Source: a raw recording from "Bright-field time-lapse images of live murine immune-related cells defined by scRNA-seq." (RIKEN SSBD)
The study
The depositors filmed single live mouse cells in bright field, then isolated each with an automated cell picker and profiled it by single-cell RNA sequencing, which gave its type. One set covers three cell lines (T cell, leukemia, hematopoietic progenitor), the other primary blood CD4+ T, CD8+ T and B cells.

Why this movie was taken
It is one of many recordings pairing a cell's appearance over time with its sequenced identity; it was not chosen for a particular event. The cell is assigned to the leukemia line; the three lines were imaged as a mixture (inferred from the file name). Single panel, greyscale transmitted light, one focal plane, 20x objective, no fluorescent marker: brightness is optical contrast and depends on focus. 30 frames, 1 min apart, 0 to 29 min. The field is 32 x 32 µm (0.08 µm per pixel as shown, enlarged 4x from 100 x 100 pixels), with fixed contrast and no frames dropped or averaged. The crop appears re-centred on the cell in each frame (inferred), so travel across the dish cannot be measured. Nothing marks the picked cell; other cells in view are of unknown type. No treatment is recorded; medium, temperature and substrate are unknown.

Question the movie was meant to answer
What do the shape, outline and internal texture of a cell of this line look like over 29 min, and do they change?

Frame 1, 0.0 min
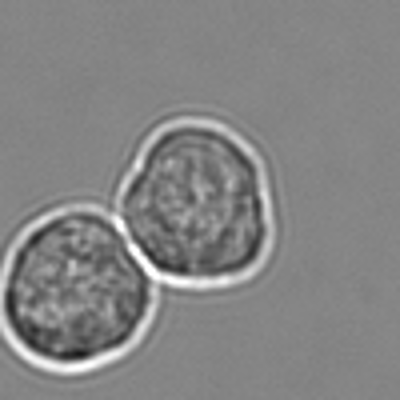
Two rounded, suspension-type blood cells sit in contact, each about 11 to 12 µm across. The central one is probably the cell later sequenced and assigned to the leukemia line; its neighbour could belong to any of the three lines. In cells of this kind, a thin actin-myosin cortex under the plasma membrane carries tension that pulls the cell round, and local changes in actin assembly, contractility or membrane attachment let the outline bulge or flatten. The nucleus usually fills most of the interior, with mitochondria and vesicles packed around it. The recording asks how much this shape and texture change in half an hour without any recorded stimulus.

Both cells look intact, with continuous, sharply refracting edges and granular interiors, and neither shows the blebbing or shrinkage of apoptosis. The central cell is not at rest as a simple sphere: it has blunt corners and a shallow notch on its upper flank, next to a low bulge near the neighbour, which suggests uneven cortical tension or a weak protrusion. Its rounded inner zone may be the nucleus, though unstained texture cannot prove that. The cells flatten against each other along a short interface, which could reflect adhesion, simple crowding or a recent division; one frame cannot separate these.

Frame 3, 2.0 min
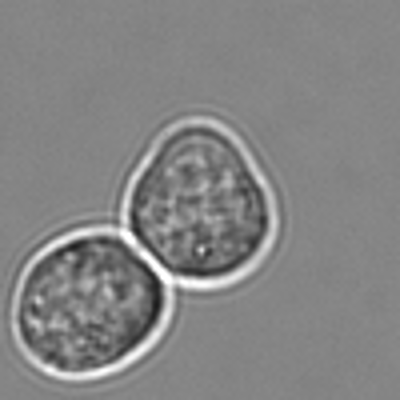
Both cells are actively remodelling their cortex, with shape changes completed within a minute. The neighbour pushes out a blunt, smooth lobe beside the contact at 1 min. The lobe holds little granular material and is set off from the organelle-rich interior by a faint arc, so it is probably a broad bleb or an actin-filled pseudopod that excludes organelles. By 2 min the cell is a smooth oval with no separate lobe: it either retracted the lobe or let cytoplasm flow in. One-minute sampling cannot tell which, and without an actin or membrane label neither can the mechanism.

The central cell has lost its notch and side bulge by 1 min, then narrows at the end away from its neighbour, as expected if cortical tension or protrusion shifts around its edge. The contact persists and straightens through all this despite open space around the pair, which favours some adhesion over mere crowding; recent division remains possible.

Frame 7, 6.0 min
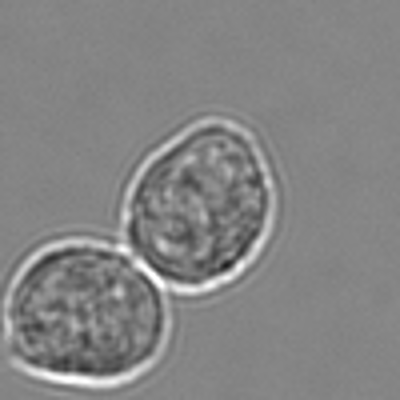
The central cell keeps putting out and relaxing a bulge at its free end, opposite the contact, so its cortex appears to be persistently weaker or more protrusive there. The narrowed tip rounds off at 3 min, then re-extends at 4 and 5 min, when a slight shoulder marks its base. By 6 min it leans to one side, with one flank flattened. Granular material lies well inside the tip by 5 to 6 min, so cytoplasm probably flows into it. Local actin assembly or pressure from contraction elsewhere could each drive this.

The neighbour goes from oval to nearly round at 4 min, then angular, and by 6 min flattens one side into a corner facing away from the contact. The rim is faint at that corner, possibly the start of a lobe.

The interface holds through these changes, strengthening the case for adhesion. Interior granules rearrange each minute, through mixing, cell rotation or focus drift; the compact refractile granule of 2 to 3 min is no longer distinct afterwards.

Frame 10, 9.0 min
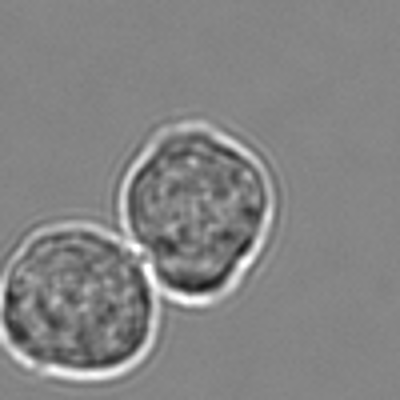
The central cell now protrudes in two places, so the earlier idea of one persistently weak site at its free end was too narrow. At 7 min its body tapers toward the contact while the rim of its free end breaks into small bumps, probably ruffles or tiny blebs. At 8 min the free-end bulge is large and a concave notch cuts one flank. By 9 min that bulge has shrunk to a low cap and the notch has smoothed out, while a rounded lobe stands beside the contact. Opposing indentations mark the lobe's base, and one lies where the cortex has stayed dark since 6 min. Probably, local contraction pinches there and pressure pushes cytoplasm into softer cortex; actin-driven protrusion could look similar. The pinch is off-centre and reveals nothing about division.

The neighbour's faint corner becomes a ragged rim with tiny bumps at 7 min, much like the central cell's free end, and is smooth by 8 min. At 9 min it carries a low cap with a faint inner arc, like its earlier lobe.

The interface lengthens at 8 min, then shortens and kinks without separating: the attachment is deformable.

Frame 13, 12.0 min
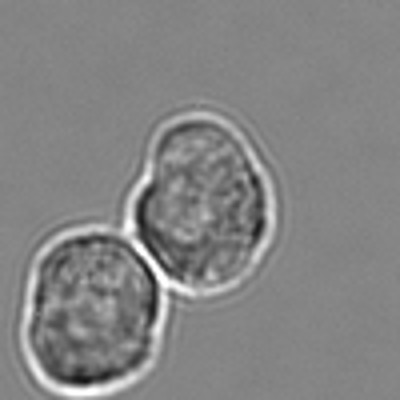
The central cell shifts its protrusion back to the free end. By 10 min the lobe beside the contact has merged into a smooth contour as the low cap opposite swells. At 11 min that cap is a distinct head behind a two-sided waist, and by 12 min the waist has opened on one flank, leaving a notch on the other. Granules fill the head, so cytoplasm entered it. A contractile cortical ring that squeezes and then relaxes would explain this, with pressure driving the flow; actin-driven protrusion remains possible. The waist's partial reversal argues against a committed division furrow.

The neighbour briefly becomes angular at 11 min, with a faint, broad margin and inner arcs on its outer side, probably thin, organelle-poor cytoplasm. By 12 min it is a smooth oblong. A ring-like body, perhaps a vacuole, appears only at 11 min and could reflect focus.

The interface straightens and lengthens to about 5 µm, consistent with deformable adhesion that survives both cells' reshaping.

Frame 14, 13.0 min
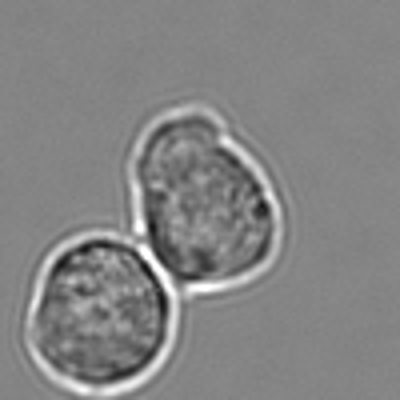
The central cell moves its indentation to the other flank within a minute while keeping its free end protruded. The notch left by the waist at 12 min has smoothed out, and a sharper one now cuts the opposite flank, nearer the tip, so the head has become a smaller cap leaning to one side. The body behind it is broader, so some cytoplasm probably flowed back. A pinch that switches sides fits shifting patches of cortical contraction better than the complete ring I suggested earlier, although rolling of the cell could also move a notch. The abrupt step at the cap's edge resembles a bleb neck, but an actin-driven lobe is not excluded.

The neighbour relaxes from oblong to nearly round, as expected if its cortical tension evens out. One outer flank stays slightly flattened, with a fainter margin. Its granules have rearranged, partly perhaps through focus.

The interface shortens slightly, to about 4 µm, but holds.

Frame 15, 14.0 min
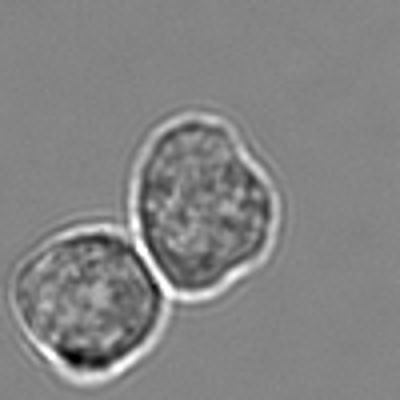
The central cell relaxes its free-end protrusion while its cortex indents at a new site. The sharp step at the cap's edge has opened into a shallow concavity and the cap has merged into the body, consistent with a bleb-like lobe being reabsorbed or its neck relaxing. A second, gentler concavity now sets off a low bulge at the contact end, leaving the outer flank between them angular. Two separate dents fit patchy, shifting contraction, though rolling could still contribute.

The neighbour pushes out a broad corner on its outer side, where its margin was faint and flattened a minute ago. Granules reach close to that edge, so cytoplasm probably filled it. A low cap with a dark crescent also appears on another flank; it may be organelle-poor cytoplasm, but thickness or focus could darken it too.

The interface straightens and lengthens by about 1 µm, suggesting that the cells spread against each other as their cortices deform.

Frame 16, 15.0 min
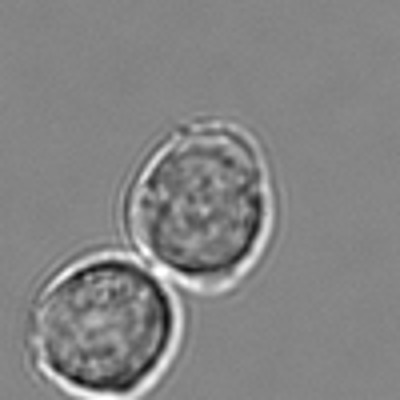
Both cells round up and lose much of their contact, as expected if cortical tension evens out and outweighs adhesion. The central cell erases both dents and its angular flank within a minute, becoming an oval that is smooth except for a few small bumps on its faint free-end rim. Its granular interior is now set back from the margin: an inner arc underlies the free end, and a pale, granule-poor crescent lies at the contact end. These are probably shallow blebs or thin actin-rich margins that exclude organelles, and the bumps may be ruffles or tiny blebs, although tilt or a focus change could also produce a double contour.

The neighbour draws in its broad corner and loses the dark-edged cap. Its outer margin is faint and broken by small bumps, as at 7 min, suggesting tiny blebs or ruffles where the corner was.

The interface shrinks to roughly half its length, ending in a small bright junction with a narrow gap opening beside it. The neighbour also pivots slightly around the central cell. The attachment therefore seems able to peel and roll, and the earlier lengthening was reversible spreading rather than steadily strengthening adhesion.

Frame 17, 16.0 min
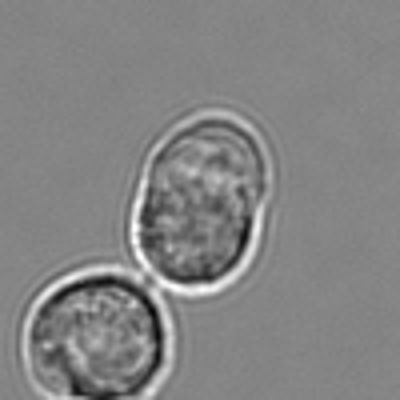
The central cell breaks its brief rounding and squeezes its middle again, swelling into a smooth dome at the free end. A sharp notch marks one flank and a shallower concavity the other, and the body is slightly longer and narrower. This fits renewed cortical contraction driving cytoplasm toward softer cortex. A fine arc still underlies the dome, with granules mostly behind it, so an organelle-poor margin is now likelier than a one-frame focus effect; it could be a bleb over its old cortex or an actin-rich cap. The pale crescent at the contact end is gone and granules reach that margin.

The neighbour replaces its faint, bumpy outer margin with a smooth, continuous edge. A dark internal cleft now sets off a paler lobe there, probably a broad protrusion filling with cytoplasm, although a fold or overlap is possible; the image border cuts it off.

The interface shrinks to almost a point, its bright junction replaced by a tiny dark gap, so the cells barely touch or have just separated.

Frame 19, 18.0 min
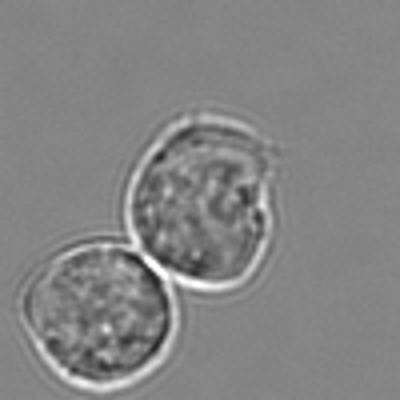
The two cells renew their contact, so the near-separation at 16 min was transient rather than the start of a lasting detachment. A straight interface of about 4 µm forms by 17 min and shortens only slightly by 18 min. Fresh adhesion, or a tether that never quite broke, could explain this; tilting of the pair could also have hidden some contact.

The central cell spreads its smooth dome into a broad, angular front with a ragged, knobbly rim at 17 min. By 18 min most of that rim is smooth again, with roughness confined to a faint corner beside the notch and inner arcs beneath. Such a margin fits actin-rich ruffles better than one large, smooth bleb, though clustered small blebs remain possible. The body also widens and the opposite concavity disappears, as expected if the mid-body squeeze relaxes; dark granules gather near the remaining notch.

The neighbour loses its internal cleft by 17 min, keeping a faint-edged outer lobe that becomes a pale, blunt corner at 18 min, probably granule-poor cytoplasm.

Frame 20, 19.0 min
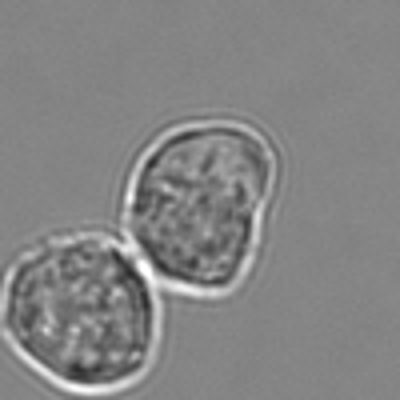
The central cell turns its ragged front into one smooth, rounded lobe. The faint, rough corner beside the notch now has a continuous edge, and the inner arcs beneath it have largely gone. Ruffles probably collapsed back or small blebs merged as a continuous cortex re-formed. The notch persists at the lobe's base as a shallower, more open concavity. The body narrows there and forms a blunt corner at the contact end, consistent with renewed mid-body contraction, although rotation could contribute.

The neighbour shows roughness now, along the flank running up to the contact: its smooth edge there becomes a row of small bumps, probably ruffles or tiny blebs. Its pale outer corner becomes sharply edged and granular, as expected if cytoplasm flowed in. A second line inside its contact-side margin may be a thin organelle-poor layer or an optical double contour.

The interface remains about 3 to 4 µm long, but its bright stretch shortens and a small cleft opens near the bumpy flank, so the contact may be starting to peel there.

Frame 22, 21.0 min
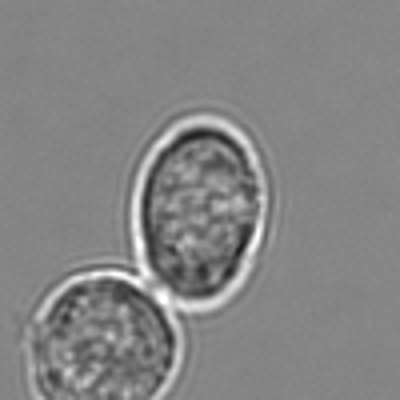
Both cells lose their angles, and their contact shrinks, but only the neighbour becomes rounder. At 20 min the central cell is still lopsided: its lobe swells sideways over a sharper notch, with bright granules at its base, probably as cytoplasm is pushed into it. By 21 min the lobe and notch are gone and the cell is a smooth ellipse, about 1.4 times as long as wide. A local contraction has probably relaxed, but the cell remains at least as elongated as before, so its cortical tension is not uniform. Its darker, thicker rim could mean a steeper edge, or a focus change.

The neighbour's bumpy flank smooths by 20 min while a blunt corner projects on the side away from the contact. It then rounds up, keeping a faint-edged bump on its outer flank, probably a small bleb or ruffle.

The peeling I suspected at 19 min did not continue directly: the cleft closes into a straight interface of about 4 µm, then contact shrinks to roughly 2 µm or less. At 15 min such a loss came with rounding of both cells; here the central cell stays elongated. Rounding is therefore not needed for the contact to shrink. Tension pulling against weak adhesion could still explain it, as could one cell tilting or rolling away.

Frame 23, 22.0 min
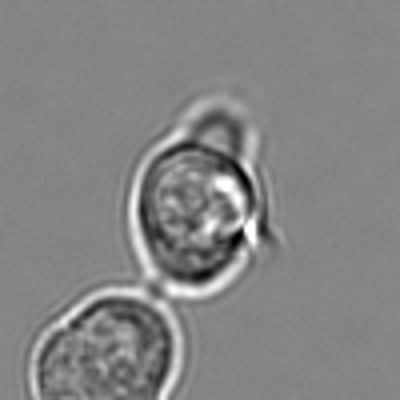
The central cell abruptly shows a smooth cap at its free end, a strongly refractile flank and a spike, and its granular body is shorter and rounder. The cap is about 4 to 5 µm wide and almost free of granules, with a dark contour between it and the body. It could be a bleb, with membrane lifted off the old cortex, filled by fluid that contraction squeezes from the body; a young bleb starts without filamentous actin and can be pulled back once a cortex forms (PMC3989058). Its halo is blurred, however, so it lies out of the focal plane. A thin second contour also runs from it outside the granular body, down the refractile flank to the spike.

That arrangement may mean a larger lobe or sheet rising out of focus, with the spike at its edge. Other recordings of this line show single cells with both a smooth, granule-poor knob and spiky ruffles, so a developing polarised form is as plausible as a simple bleb. An overlapping third cell is possible, though none is seen approaching a minute earlier. The smooth remainder of the outline gives no sign of lysis.

The neighbour leaves its rounded state, indenting its outer flank beside a broad lobe. Contact narrows again to a tiny dark junction.

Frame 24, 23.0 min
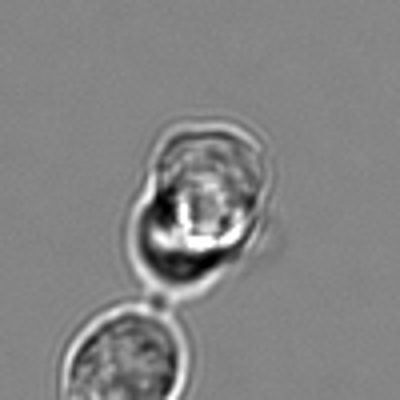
The central cell replaces its clear cap with a broad, granular dome, so the cap was reabsorbed, filled by cytoplasm or carried out of view within a minute. The cell shortens, and a new step indents the flank opposite the refractile spike, marking the base of the dome. This fits contraction pushing cytoplasm toward the free end, although rolling could also move the indentation.

The strong refractility spreads rather than fading: a thick bright band now crosses the body around a paler rounded zone, while the contact end turns smooth and dark. A lobe tilted or folded out of focus could act as a lens here. In another recording of this line, one isolated cell shows an equally bright band edged by a dark crescent, so neither a second cell nor injury is needed. The spike has gone, leaving only a faint blur, which makes an attached particle less likely. The continuous outline and retained contrast argue against lysis.

The neighbour smooths into an oval, losing its indentation. The pair still meets only at a tiny dark junction, possibly a residual adhesion or short tether.

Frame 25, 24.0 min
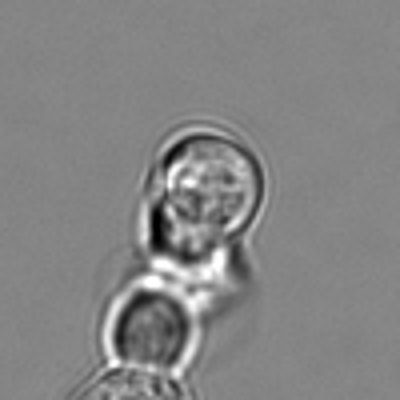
The pair now shows three rounded bodies in a row. The central cell is a round, granular body with a second, smooth, dark body between it and the neighbour, and the row is several micrometres longer. The dark body may be the smooth, dark contact end seen at 23 min, now drawn out beyond a refractile neck, or a process of the neighbour. Single cells of this line in other recordings carry just such a dark, granule-poor knob on a short neck, so a new knob-like process on one of the two cells is a good explanation. A small separate cell that slid free remains possible.

Overlap could also have produced the bright band of 22 to 23 min, but one cell with a raised lobe would do the same. Blurred material and faint halos around the neck show that parts lie out of focus, so tilt contributes. Neither a division furrow nor cell lysis is established: the granular body keeps a clean outline and contrast.

The dark body meets the neighbour's granular part along about 5 µm, which is renewed contact if it is not the neighbour's own process.

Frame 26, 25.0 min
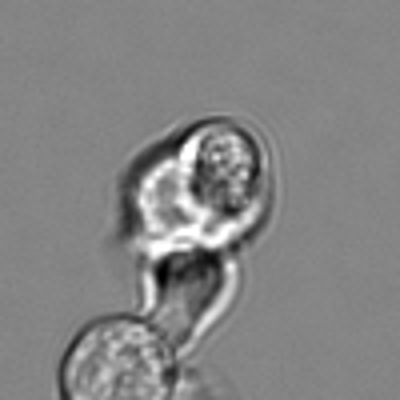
The smooth middle body stretches from a round form into a tapered stalk, while the upper body becomes more deeply lobed. The stalk is broad and dark beneath the central cell and narrows to about 3 to 4 µm at the neighbour's edge. It still lacks distinct granules, as an organelle-poor process would. The neighbour's rounded outline runs unbroken past its tip, which could mean that the stalk belongs to the central cell and is anchored there by weak adhesion. The neighbour's body could equally overlie the base of its own process, and faint blurred material beyond the stalk shows that something lies at another depth. Its owner therefore cannot be told.

The single granular sphere of 24 min gives way to a compact granular oval beside a paler, bright-edged compartment. Strong contraction could crowd organelles into one lobe and push fluid into another; overlapping cells or tilt could give the same pattern. Active single cells of this line elsewhere show equally dark and bright lobes and go on changing shape, so the lobing alone is weak evidence for apoptosis. No fragments have clearly detached, and these compartments do not establish division.

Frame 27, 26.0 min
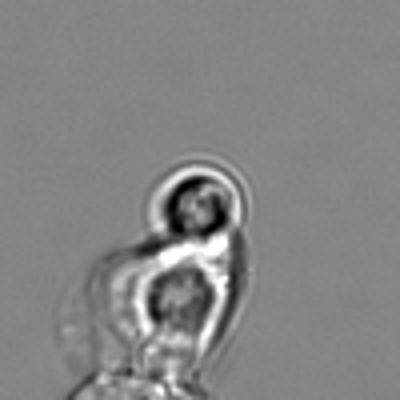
The two cells now present two similar dark bodies, one above the other and about 7 µm apart, beside pale out-of-focus material. The upper is a compact sphere about 5 µm across, not counting its bright halo; a refractile neck separates it from the lower, dark-rimmed body. Both resemble the smooth knobs that single cells of this line carry in other recordings, so they are probably the tips of two processes, seen partly end-on. Strong cortical contraction squeezing one cell into two lobes could look similar. The sphere's halo and lack of sharp granules fit a structure lifted out of focus and do not prove that its contents condensed.

A pale, nearly granule-free veil with nested faint outlines newly spreads from one flank toward the neighbour. It may be a thin sheet or ruffle, a swollen bleb of dilute cytoplasm, or a cell body out of focus. Injury or early apoptosis is not excluded, but no fragment has clearly separated and nothing marks cell death.

The lower body still reaches the neighbour and carries coarse texture near its base, as expected where a smooth process joins a granular body. The neighbour's visible edge looks intact.

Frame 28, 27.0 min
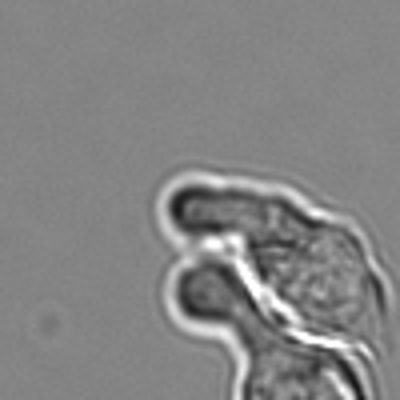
The system now reads best as two intact, polarised cells lying side by side. Each has a granular body and a smooth, organelle-poor lobe pointing the same way: a finger about 7 µm long and 4 µm wide on the upper cell, a shorter knob on a narrow neck on the lower one. In three other recordings of this line, single cells carry a similar smooth knob or tapered tail, often with ruffles or spikes at the opposite end. A trailing uropod is therefore the likeliest reading, although a pseudopod or pressure-driven lobe would also exclude organelles and direction of travel is unknown.

The two lobe tips lie about 7 µm apart, as the two dark bodies did at 26 min, which supports their being the same structures; the veil was probably a blurred cell body. The lower knob runs into the lower cell's granular body, so the dark middle body of 24 to 26 min was probably this cell's process. Continuous edges and intact granular bodies weaken injury or apoptosis.

A bright, narrow boundary with a few dark bridges separates the cells along much of their flanks, so they are closely apposed, perhaps adhering at points. The crop is now centred on the upper process rather than a cell body, and the rearrangement is so abrupt that neither cell can be traced securely back to the original pair.

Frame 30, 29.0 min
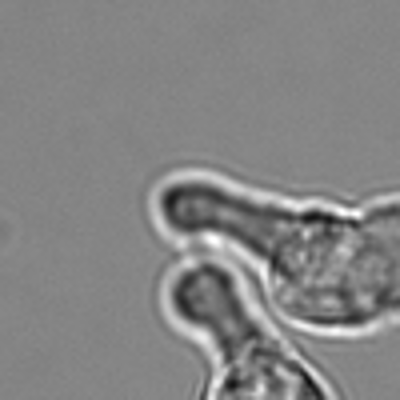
Both cells keep one smooth, knob-ended tail while their granular bodies reshape. Two minutes is too short to call this polarity stable, but in other recordings of this line similar processes persist or recur through the half hour. The upper tail thins into a club about 9 µm long. At 28 min its body is round, pale and thin-edged; by 29 min it is elongated, with a notch on one flank, and extends beyond the image. The lower knob seems cut off by a dark contour at 28 min but joins its body through a clear neck at 29 min, weakening the idea of a separate small cell.

A tail that outlasts changes of the body fits a uropod, near which RhoA and ROCK drive actomyosin contraction in leukocytes (PMC7073024). A faint out-of-focus speck recedes behind the tail tips, as if the bodies led, but it may be drifting, so a leading pseudopod is not excluded.

The bright seam with its dark bridges is lost; the bodies still touch or overlap at 28 min and diverge by 29 min, consistent with peeling of weak contacts, though the tail tips stay close. Over 29 min, shape and texture changed repeatedly without established division or death, but which cell was sequenced remains uncertain.

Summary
Each cell's shape probably reflects a balance between actomyosin contraction, cytoplasmic pressure and local cortical strength, while weak adhesion links the pair. From 0 to 21 min, two rounded blood cells repeatedly bulged, notched and relaxed, mostly within one or two minutes. The central cell favoured its free end, where the rim turned bumpy at 7, 15 and 17 min, but also protruded beside the contact at 9 min; its indentations changed flanks at 12 to 13 min, fitting shifting patches of contraction. Contact lengthened and shrank reversibly, nearly vanishing at 16 min, renewing by 17 min and falling again at 21 to 23 min. At 22 min a smooth, granule-poor cap, a spike and a second outer contour appeared together, followed by refractile, strongly lobed forms through 26 min, where overlap or tilt hides which parts belong to which cell. By 27 min two polarised cells lay side by side, each with a granular body and a smooth, knob-ended process. These processes persisted to 29 min while the bodies reshaped and diverged. They are probably uropods, but mechanism and travel direction remain unproven. Neither division nor death was established.

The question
The movie answers partly. Shape, outline and visible texture all change. Early cells are compact and granular, with edges that alternate between smooth (21 min), notched (13 min) and locally ragged or faint (17 to 18 min). Later cells have granular bodies that round and elongate, and smooth, organelle-poor processes (27 to 29 min). The frames from 22 to 26 min show drastic change but are hard to interpret, because overlap and focus can mimic altered texture. Three other recordings of this line help: their cells are polarised in most frames, with a smooth knob or tail and often a ruffled or spiky opposite end, and they show similar refractile lobes without a second cell. The late form here matches them. The rounded early form looks more like the one progenitor recording compared, although one leukemia cell also rounded up briefly. The picked cell is unmarked and cannot be traced through the rearrangement, so the early features cannot be securely assigned to the leukemia line.

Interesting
1. The rounded pair gives way to two polarised cells with processes pointing the same way. Both cells could have polarised together through a shared cue or contact signalling; chronic lymphocytic leukemia cells can also polarise spontaneously (PMC7010256). Alternatively, other cells moved in and the crop followed one of them, though none was seen approaching at 21 min. Confidence: moderate for late polarity, low for a switch by the same cells. Test by replaying the uncropped field, then filming isolated and paired cells with myosin and uropod markers (CD44 or phosphorylated ERM).

2. Contact shrinks and recovers without a fixed link to cell shape. At 15 min it falls as both cells round; at 21 min it falls while the central cell stays elongated. Tension may compete with weak adhesion, but rounding is not required. Confidence: moderate for reversible contact, low for the cause, since tilt can hide contact. Test with membrane imaging in three dimensions, integrin blockade and myosin inhibition.

3. The granule-poor cap at 22 min precedes the knob-ended processes. It could be a pressure-driven bleb, an early uropod-like knob seen out of focus, or part of an overlapping cell. Confidence: low. Test with fast three-dimensional imaging of actin, myosin and membrane, plus annexin V to check for early death.

